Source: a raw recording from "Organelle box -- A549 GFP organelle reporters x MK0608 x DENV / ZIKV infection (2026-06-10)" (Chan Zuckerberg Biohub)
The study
Live A549 human lung adenocarcinoma cells carry one GFP organelle marker and one mCherry virus reporter, and are filmed with or without dengue or Zika virus, with the antiviral MK-0608 (blocks viral genome replication) or its solvent DMSO.

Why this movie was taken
It is one field of many in a survey crossing marker, drug and infection, not chosen for what it shows. Here, well D3: dengue virus plus MK-0608, 30 µM. Top left: GFP-G3BP1 (stress-granule marker), a maximum projection that may miss part of the cells' depth. Top right: label-free phase, one plane. Bottom left: mCherry pAL40, a dengue infection sensor. Bottom right: merge, GFP green, mCherry magenta. From general knowledge, not the record, such sensors are anchored in the endoplasmic reticulum and move into the nucleus once the viral protease cuts them. Four frames, at 0, 6, 12 and 18 h after the first; filming began a few hours after virus was added. Virus dose and time of drug addition are not given. 0.352 µm per pixel; fluorescence at gamma 0.7, brightest parts can saturate; no bleaching, drift or focus correction. Cells can move, divide or detach unseen between frames.

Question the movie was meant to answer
With virus and MK-0608 present, do the distributions of G3BP1 and the sensor change over 18 h, and in which cells?

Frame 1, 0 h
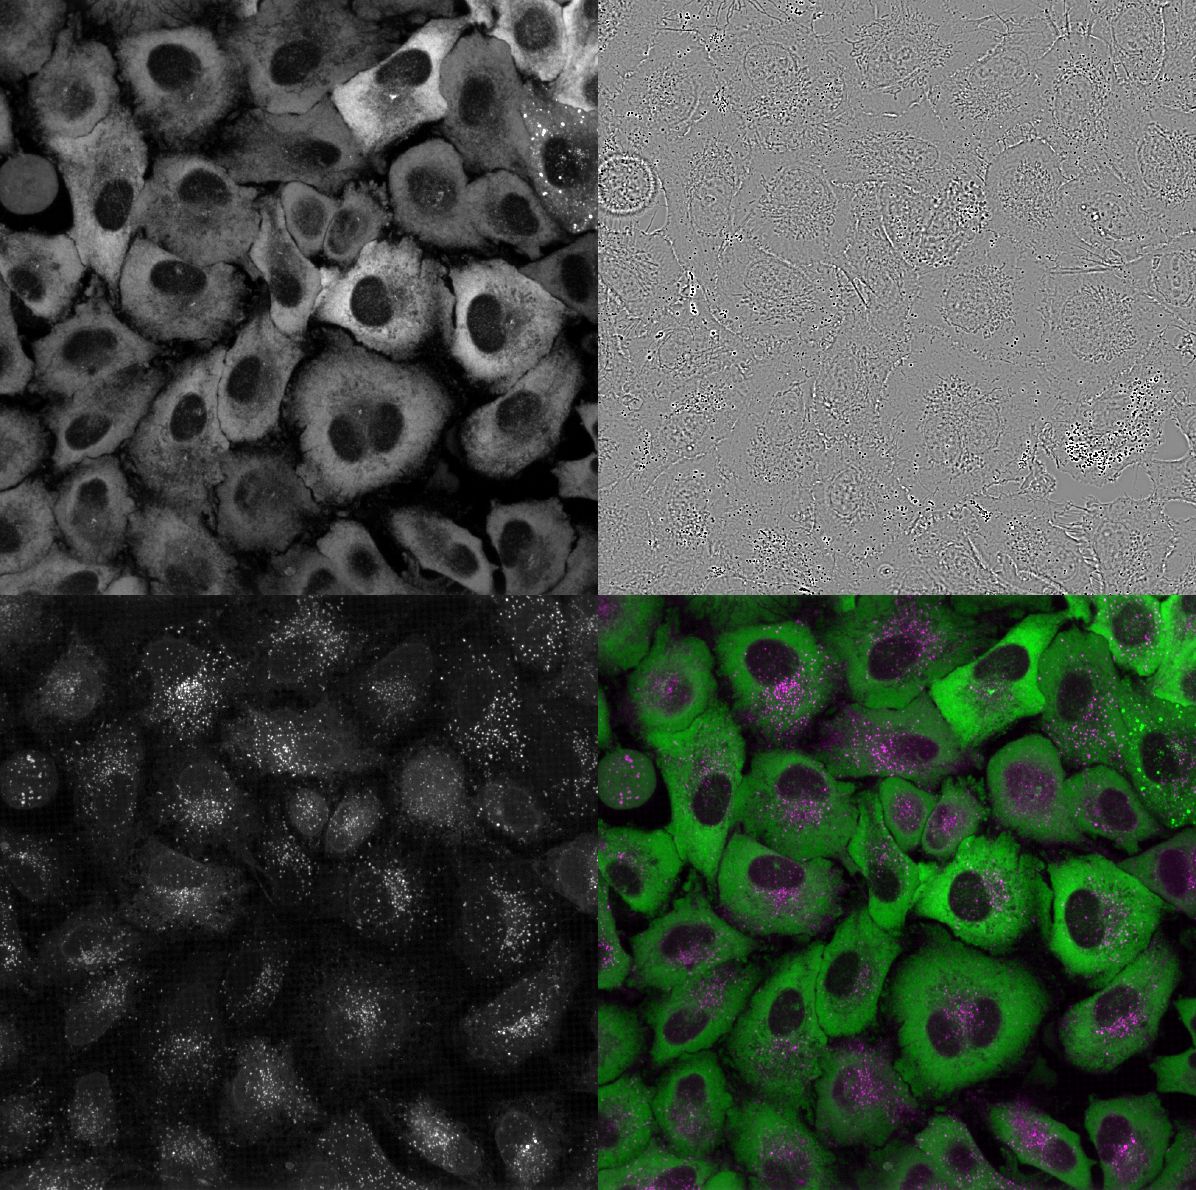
These A549 lung cells show no general stress-granule response: nearly all keep GFP-G3BP1 spread through the cytoplasm and out of the nucleus. G3BP1 binds RNA, and when translation stalls and free mRNA accumulates, it condenses with that mRNA into stress granules. Diffuse G3BP1 does not prove normal protein synthesis, since dengue virus can repress host translation without granules in other human cells (PMC5225315). One cell near the upper right edge already holds many bright G3BP1 foci. These are probably stress granules, though a single frame cannot tell them from aggregates of the tagged protein. Its nucleus holds no more mCherry than its cytoplasm, so the foci came without visible sensor release.

Dengue genomes are translated at the endoplasmic reticulum, and the viral protease made there should cut the sensor and send mCherry to the nucleus. MK-0608, a nucleoside analogue, should stop the polymerase copying the genome, leaving little protease beyond what incoming genomes encode. The experiment asks whether that block holds.

The sensor looks uncut. A faint cytoplasmic haze with rims around many nuclei fits its ER anchor, and brighter puncta clustered beside the nuclei are probably lysosomes, where mCherry fluorescence persists (PMC3931630). Hazy mCherry over a few nuclei, as in a rounded cell right of centre, is probably ER above or below them, because uninfected wells show it too. Most cells are spread and intact, and one is binucleate. A round cell at the left edge is probably in mitosis: G3BP1 fills it without a nuclear gap, as after the nuclear envelope breaks down.

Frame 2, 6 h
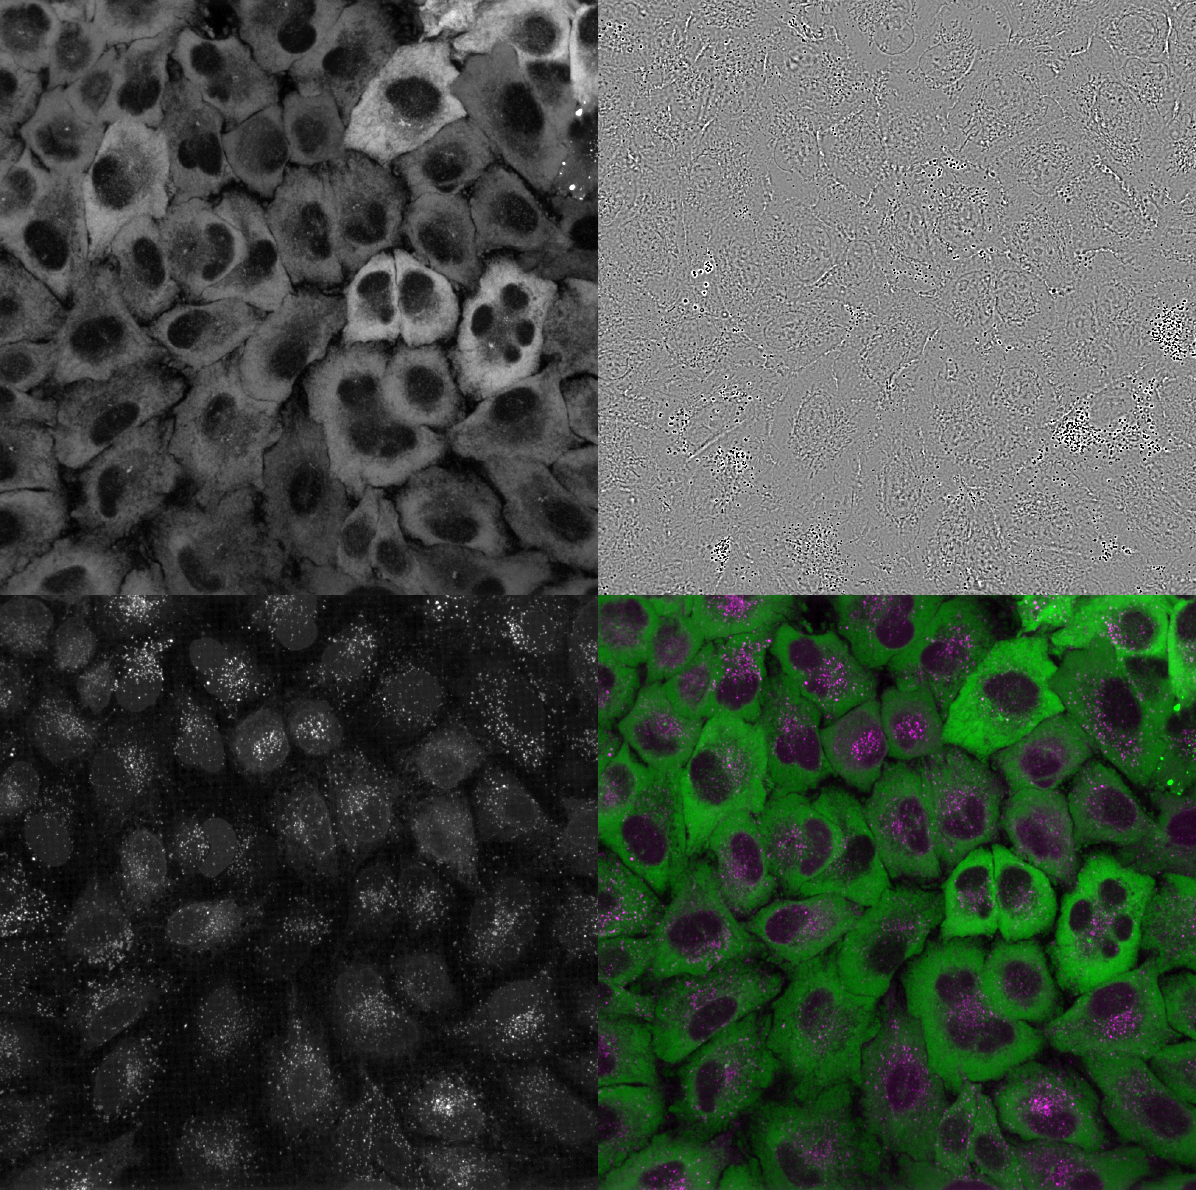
The cells have mostly kept growing and dividing rather than arresting or dying: the sheet holds roughly half again as many nuclei, in smaller cells, and the bright G3BP1 cell right of centre has become a pair sharing a straight border. Some divisions probably misfired. The pair's bright neighbour, with one nucleus before, now appears to hold four nuclear bodies, as after multipolar mitosis or failed cytokinesis. The large binucleate cell has also changed: it now holds several lobed nuclear bodies, and a small single-nucleus cell with its own border indents its flank, probably a daughter. Lobed and multiple nuclei are also common in uninfected wells with and without MK-0608, so neither virus nor drug is needed; A549 instability or light could contribute.

G3BP1 stays diffuse, so there is still no widespread stress-granule assembly. At the upper right edge, fewer, coarser foci are in view in what is probably the same cell, now partly outside the field; fusion of granules or tagged-protein aggregates fits.

Most sensor is still in puncta and ER haze, but about one nucleus in six now outshines its surrounding cytoplasm with an even mCherry fill. Uninfected wells reach about one in twenty at this time although their cells divide too, so trapping at mitosis is a poor explanation and early cleavage by dengue protease is likelier. In dengue fields without drug, a third or more of nuclei have already filled, so release under MK-0608 appears slow rather than absent.

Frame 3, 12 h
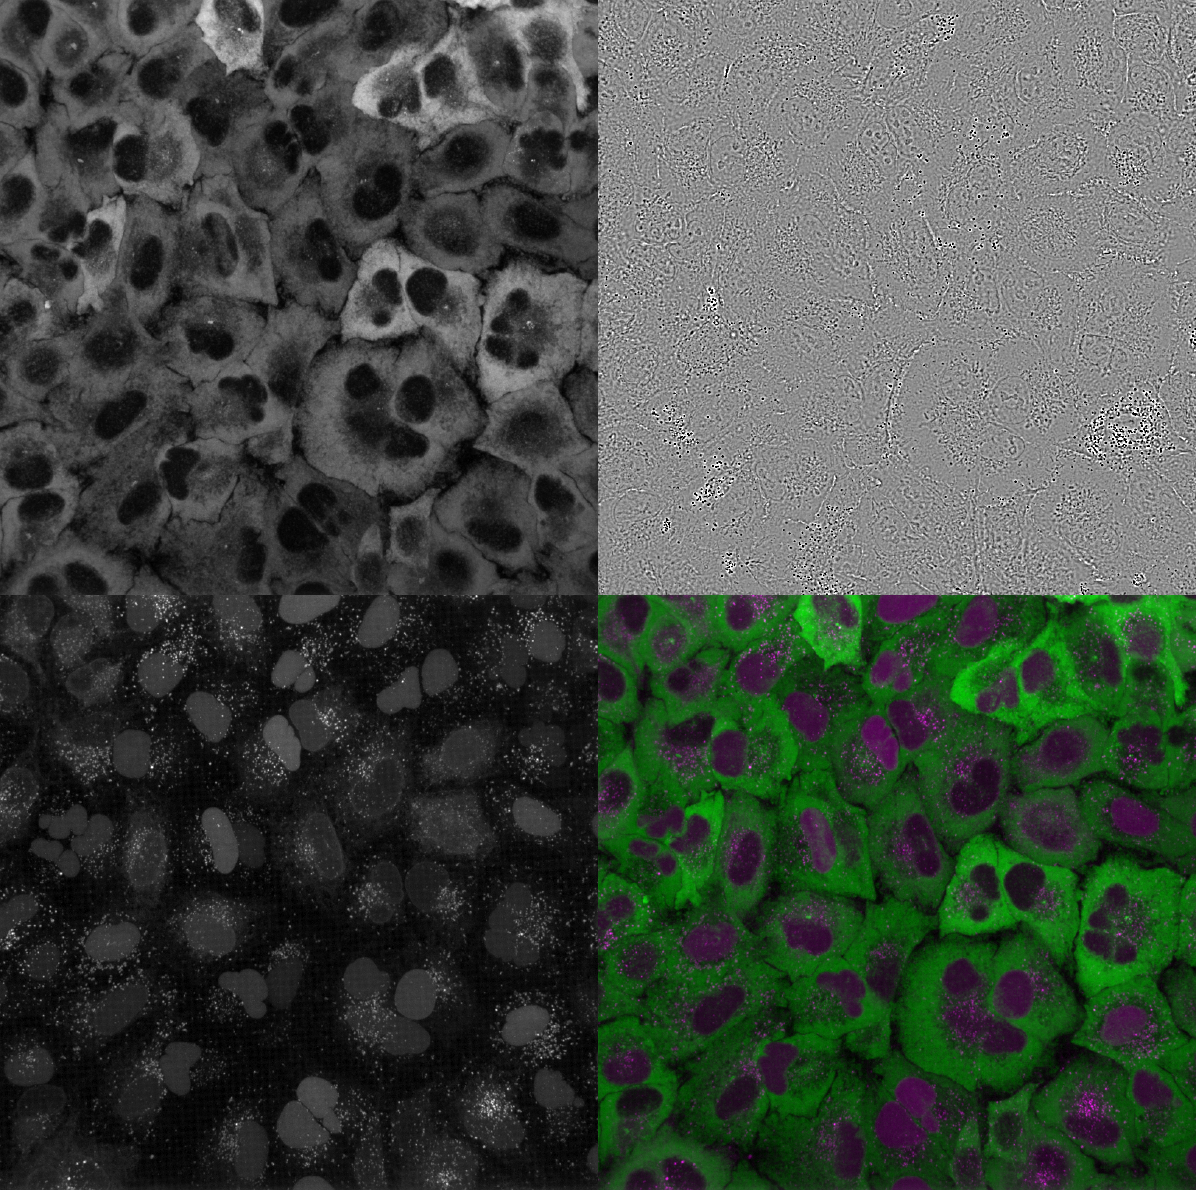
The sensor's mCherry has now accumulated in many nuclei, evenly filling oval and lobed nuclei alike; over two-fifths outshine their surrounding cytoplasm, while the ER haze thins and the perinuclear puncta partly dim. Release by the dengue protease and nuclear import would produce this, so MK-0608 has not blocked infection completely. Protease from incoming genomes or from replication before the drug acted could suffice. Virus-independent breakdown is unlikely, because uninfected wells with or without the drug show almost no nuclear filling at this time. In dengue fields without drug, nuclei are more than twice as bright, so the drug well is behind.

Trapping at mitosis explains less of it: the G3BP1-bright cell beside the pair still carries its cluster of nuclear bodies, yet they are about twice as bright in mCherry as before. The giant cell's nuclei have gained too, and the nucleus of the small cell pressed into its flank is the brightest of that group. Response is uneven, and nuclei in the G3BP1-bright pair stay dim.

G3BP1 remains diffuse, so sensor relocation comes without widespread stress-granule assembly. The coarse foci at the upper right edge are gone; they may have dissolved, but the cell was already crossing the edge and may simply have left. More cells carry lobed or multiple nuclei, including a left-side cell with several nuclear fragments, so mitotic failure probably continues.

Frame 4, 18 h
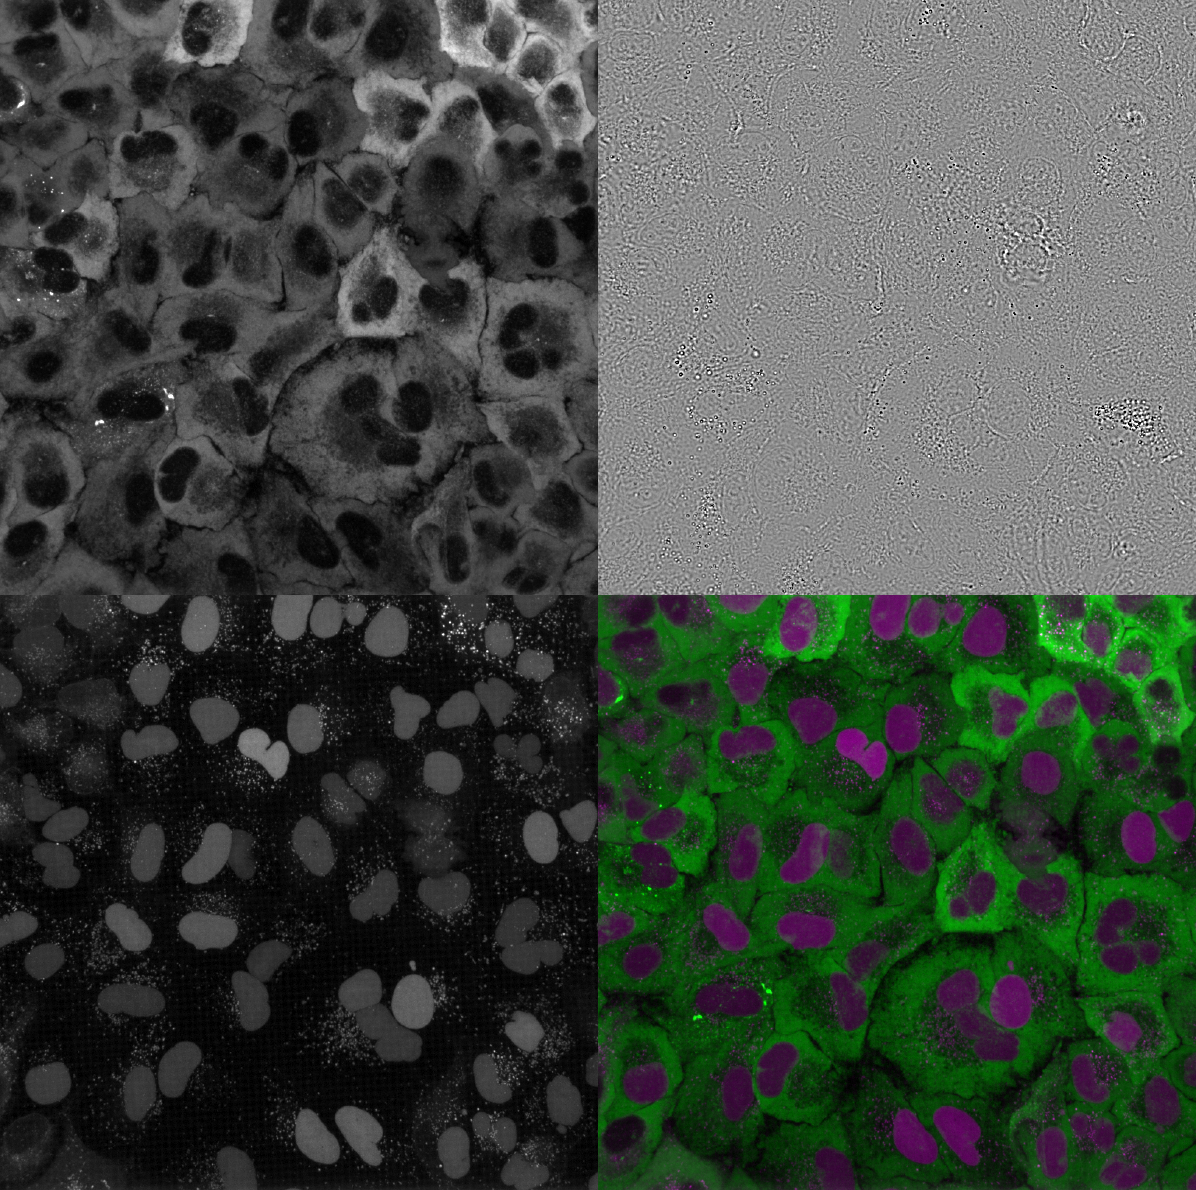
The sensor's mCherry keeps building up in nuclei, now in about three-quarters of them, while perinuclear puncta and ER haze fade further. Total mCherry barely changes, so this is mainly relocation. Some dimming of puncta also occurs in uninfected wells, so not all of it reports cleavage. Even the G3BP1-bright pair's nuclei, dim at 12 h, have gained signal, so their lag was a delay rather than resistance. Uninfected wells, with or without MK-0608, still show almost no filled nuclei, so the rise depends on virus; protease that persists or is still being made despite the drug fits. Nuclei here remain dimmer than in dengue fields without drug, consistent with slowed rather than abolished viral protein production. Some cells in the upper right corner keep bright puncta and dimmer nuclei. Right of centre, a hazy, two-lobed rounded cell is probably finishing division with its sensor still uncut.

At the giant cell, one nucleus is clearly brighter than the others. It probably belongs to the small neighbour pressed against or over it, which had its own border and responded more strongly.

G3BP1 has condensed in a few cells: coarse foci at both ends of one nucleus left of the giant cell, and smaller foci near the left edge. These are probably stress granules or tagged-protein aggregates. Dengue fields without drug now hold several times as many such cells and uninfected fields none, which ties most foci to infection. These cells' nuclei have filled with mCherry but are not the brightest, so strong sensor release does not predict condensation.

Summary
The sensor holds mCherry outside the nucleus until it is cut, by design by the dengue protease, and released mCherry can then enter. At 0 h these A549 cells kept mCherry in a faint ER-like haze and brighter perinuclear puncta, probably lysosomes. About one nucleus in six outshone its cytoplasm by 6 h, over two-fifths by 12 h and three-quarters by 18 h, as haze and puncta faded. Total mCherry barely changed, so the signal mainly moved. G3BP1 remained excluded from these nuclei, so general nuclear leakage is unlikely.

G3BP1 should condense with untranslated mRNA when translation stalls. It stayed diffuse in most cells throughout, which argues against widespread stress-granule assembly at the sampled times but not against translation repression, which dengue can cause without granules (PMC5225315). Foci filled one upper right cell at 0 h, were fewer and coarser in view at 6 h as it crossed the edge, and were gone by 12 h. New foci appeared in a few left-side cells by 18 h.

The sheet grew more crowded, mainly by 6 h, while lobed and multiple nuclei became common, probably through failed mitosis.

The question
Largely answered. The sensor clearly relocates: nuclear mCherry is weak at 0 and 6 h, plain in many cells at 12 h and widespread at 18 h. Single-nucleus and multinucleated cells both respond. At 18 h, some cells near the upper left and the lower left corner keep hazy cytoplasmic mCherry with dim nuclei, probably uncut sensor, and some at the upper right keep bright puncta. G3BP1 changes only in a few cells, at 0 and 6 h on the right and at 18 h on the left. Uninfected fields with and without MK-0608 show no such relocation (5% of nuclei or fewer at 18 h), so it depends on virus; a similar ER-anchored reporter also moves only in infected cells (PMC9640912). Dengue fields without drug reach at 6 h nearly what this field reaches at 12 h, and their 18 h nuclei are about 1.6 times brighter. MK-0608 therefore appears to slow sensor release by roughly 6 h and keep G3BP1 foci rare, without preventing release. Only one or two fields were compared per condition, so differences between wells remain possible. Whether the remaining protease comes from incoming genomes or from residual replication needs viral RNA and NS3 measurements.

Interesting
1. Multinucleated and fragmented nuclei accumulate, clearly by 12 h. Mitosis or cytokinesis probably fails; I am confident of the nuclear shapes, not the cause. Uninfected cells with or without MK-0608 also show them commonly, so neither virus nor drug is required. Filming every few minutes with a histone marker, at normal and lower light doses, would separate inherent instability from light damage.

2. The giant cell's brightest nucleus at 18 h probably belongs to the neighbour that had its own border at 6 h, perhaps a daughter of the original binucleate cell. Overlap, engulfment or fusion could explain their contact; I favour overlap, with low confidence. Unequal release in two cells so close would mean that sensor cutting is set cell by cell. Membrane labelling and confocal stacks would decide, and two-colour mixed cultures would test fusion.

3. G3BP1 foci look infection-linked yet follow something other than sensor cleavage. At 18 h two groups of foci-bearing cells stood out here, about eight in each dengue field without drug and none in uninfected fields; still, the foci-bearing cells here do not have the brightest mCherry nuclei, and the 0 h cell had foci with no nuclear mCherry. Viral RNA load may be the trigger, or the foci may be tagged-protein aggregates; confidence is low with so few cells. Stain for poly(A) RNA, eIF3, double-stranded RNA and viral NS3, and test whether cycloheximide dissolves the foci.

